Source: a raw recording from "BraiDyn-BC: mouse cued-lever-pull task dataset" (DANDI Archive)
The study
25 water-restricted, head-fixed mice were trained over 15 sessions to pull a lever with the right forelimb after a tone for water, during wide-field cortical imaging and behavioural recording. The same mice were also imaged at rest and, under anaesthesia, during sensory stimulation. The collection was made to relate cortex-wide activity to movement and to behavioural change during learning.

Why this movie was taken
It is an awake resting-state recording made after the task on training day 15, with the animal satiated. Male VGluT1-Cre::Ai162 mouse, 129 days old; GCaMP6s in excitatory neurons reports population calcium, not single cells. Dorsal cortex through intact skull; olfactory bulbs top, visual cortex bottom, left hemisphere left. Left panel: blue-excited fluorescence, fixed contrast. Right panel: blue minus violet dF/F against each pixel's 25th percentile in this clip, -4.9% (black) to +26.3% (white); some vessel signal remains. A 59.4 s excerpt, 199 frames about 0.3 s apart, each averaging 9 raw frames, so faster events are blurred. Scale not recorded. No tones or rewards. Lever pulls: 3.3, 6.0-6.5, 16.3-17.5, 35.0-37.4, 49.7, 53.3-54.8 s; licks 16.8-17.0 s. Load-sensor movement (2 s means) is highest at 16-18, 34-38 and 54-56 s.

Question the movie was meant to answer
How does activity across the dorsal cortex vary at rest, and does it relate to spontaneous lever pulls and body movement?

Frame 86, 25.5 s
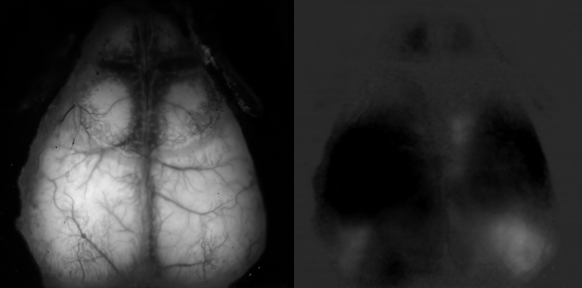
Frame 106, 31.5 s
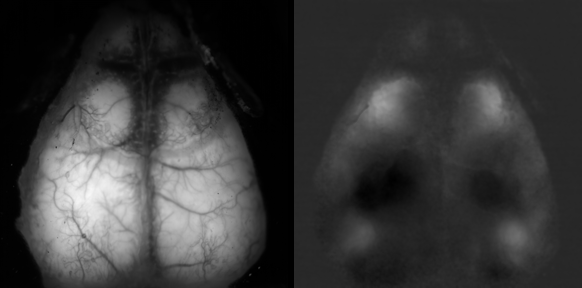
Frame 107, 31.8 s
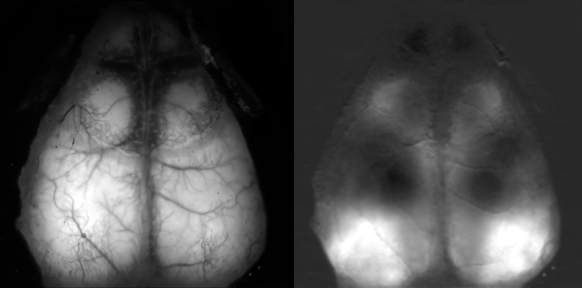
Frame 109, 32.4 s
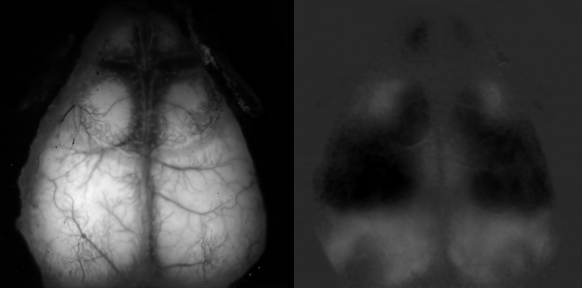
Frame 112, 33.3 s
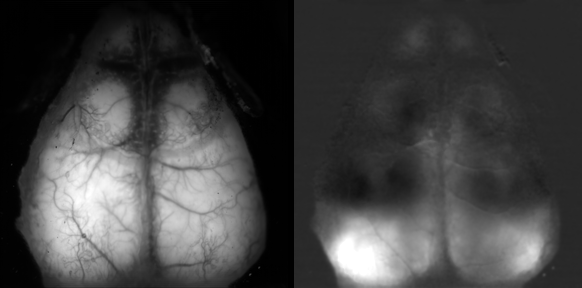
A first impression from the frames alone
Brief, near-ceiling bilateral visual surges at rest, each opened by small posterolateral patches. Seen: paired posterolateral patches at 23.7 and 31.5 s (and at 33.0 s in the notes) are followed within one frame by surges at 24.0, 31.8 and 33.3 s, with another at 34.2-34.5 s. The surges are the strongest cortical events in the clip, have an abrupt anterior border, and halve in about 0.3-0.6 s. No tone, reward or logged pull coincides. Known: GCaMP6s decays slowly, so such a drop implies a very short volley. Inference: this could be a shared thalamocortical event, a blink or saccade response, a change in how much excitation light reaches the eyes, or an epileptiform-like event. A consistent local starting site argues against a purely global arousal input.

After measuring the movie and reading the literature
Brief paired flashes of activity in visual cortex
In one minute of rest, an awake mouse's visual areas lit up on both sides four times for about half a second with no logged tone, reward or overlapping pull; similar brief events appeared in four of five other movies, and what triggers them is untested.

What causes these surges is untested: eye video, 30 Hz frames and electrophysiology were not available. What is seen is solid. In 4 of 4 reported cases (24.0, 31.8, 33.3, 34.2-34.5 s) visual cortex of both hemispheres rose by about 12-25 dF/F points, with a half-prominence width of 0.49-0.64 s. All four appear in blue fluorescence alone. Implied violet moves slightly the other way, background is flat, and image shift is 0.04 px or less. Averaging and excerpting could blur onset and bias the rate but could not create the surges.

The first reader's claim about onset is mostly not upheld. Distinct paired patches precede 2 of 4 surges; one 'patch' frame is a dim copy of the surge, one surge has none, and one run of patches led to nothing. A flash to the eye also begins at one spot and spreads (PMC4909937), so a local start would not prove internal origin.

Visual-specific events recur in 4 of 5 other movies, from three of four mice, at rest and during the task. Three results weaken a special class. In the five other movies only 16 of 37 tall visual peaks are narrow, against 4 of 4 here. Frontal cortex shows similarly brief events, up to 7 in one movie. Two of 13 task events follow a tone within 0.3 s. Over 29 events, somatosensory activity beforehand is low (rank 0.31 against 0.50, p 0.0001), but this was post hoc and reaches p 0.05 in 2 of 6 movies, with 0.055 in the main one. Low body movement does not predict surges in the main clip (p 0.65).

I favour, at about 60%, a brief volley through the visual network as part of ordinary awake activity, with an internal burst and an eye movement or light change equally likely as trigger. The nearest paper opened, PMC12894671, reports spontaneous 5-Hz V1 bouts of about half a second in voltage signals; any rhythm here is unresolved. An indicator-line epileptiform event stays at about 20%: size and briefness fit PMC5604087, but those events are typically absent in visual cortex, and induced V1 interictal events are about five times larger (PMC5550430).

The source paper, read by passages, does not describe these events; it states that no aberrant short, large events were seen (Fig. S2 not viewable). What remains new is modest: comparable-length bilateral visual calcium events are visible in this dataset, and aligning them to its right-eye videos would decide the trigger.

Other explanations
1. Eye movement, blink or incidental light change, about 30% (one of the two triggers above). For: visual and bilateral; V1 neurons respond to saccades on a grey screen (228 of 345, PMC9534749). Against: spontaneous saccade-responsive neurons only 5% in PMC10506534. Untested: right-eye video exists for 23 of 23 day-15 rest sessions but was not supplied.
2. Excitation light reaching the eyes, under 5%: carbon-resin seal and light shield in Methods, flat background.
3. Epileptiform event of the indicator line, about 20%. For: brief, bilateral, above 10% dF/F, 4 per minute, 4 of 4 tall peaks narrow in the main clip. Against: published events favour anterolateral cortex and are typically absent in visual cortex; Slc17a7;Ai95 0/7, though no entry for Ai162 appeared in the passages read; picrotoxin V1 interictal events reach about 125% dF/F; shape and side dominance vary; in other movies widths form a continuum; the source authors report no aberrant events. LFP test not possible.
4. Lamp, motion, splice or blood flow, under 3%. Positive control: the implied violet shows a dip to -4.6% in somatosensory cortex during the 35-37 s movement.
5. Movement or pull preparation, under 10% for the main clip: somatosensory cortex is near or below baseline and only the last of 4 is near a pull. Not excluded for individual events in task movies.

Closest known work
Nearest opened: PMC12894671, cortex-wide voltage imaging in awake mice; spontaneous 5-Hz bouts in V1, median 0.54 s, 0.025 per second; retrosplenial co-oscillation detailed for evoked bouts. Same: awake, spontaneous, V1, about half a second. Differs: voltage; oscillation not resolvable here. Left as new: only that comparable-length bilateral calcium events are visible in this Ai162 dataset.
PMC5604087 (opened): brief, large, bilateral flashes in GCaMP6 mice. Same: tall, narrow, bilateral. Differs: mainly anterolateral, other lines.
PMC6510533 (opened): ongoing activity largely bilateral, less so in monocular V1. Differs: discrete surges not singled out in passages read.
PMC9534749 (opened), PMC10506534 (opened): saccade responses of single visual neurons, with eye tracking.
PMC4909937 (opened): flash responses start at one spot in visual cortex, spread medially, with cingulate co-activation. Similar layout, but evoked.
PMC5550430 (opened): V1 interictal events, 0.5 s, about five times larger.
PMC3928052 (spontaneous motifs, Mohajerani 2013): not open; title seen only in reference lists.

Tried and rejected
Not runnable: eye or pupil alignment, raw-rate frames, LFP, darkness, non-indicator control. Rejected: background flicker, motion and violet origin; a consistent local start before every surge (2 of 4); a distinct class in every movie (tall peaks that are narrow: 4 of 4 main, but 16 of 37 over the five others); visual cortex as the only site of brief events (frontal events); a general link to low movement.
Limits: ROIs by eye; the event rule was set after seeing the main movie and favours brief events; circular-shift p values uncorrected and the pooled test post hoc; violet is reconstructed from 8-bit panels. Blue-only detection gives similar counts (4, 9, 4, 6, 1, 4 against 4, 8, 5, 6, 2, 4).
Processing: averaging 9 frames can widen an event or blur its onset and turn the start of a surge into a weak 'precursor' frame, but cannot create a surge. Blue-violet subtraction inflates the last surges somewhat, but blue alone keeps all four. The 59.4 s excerpt limits the rate estimate and the rest-versus-task comparison.

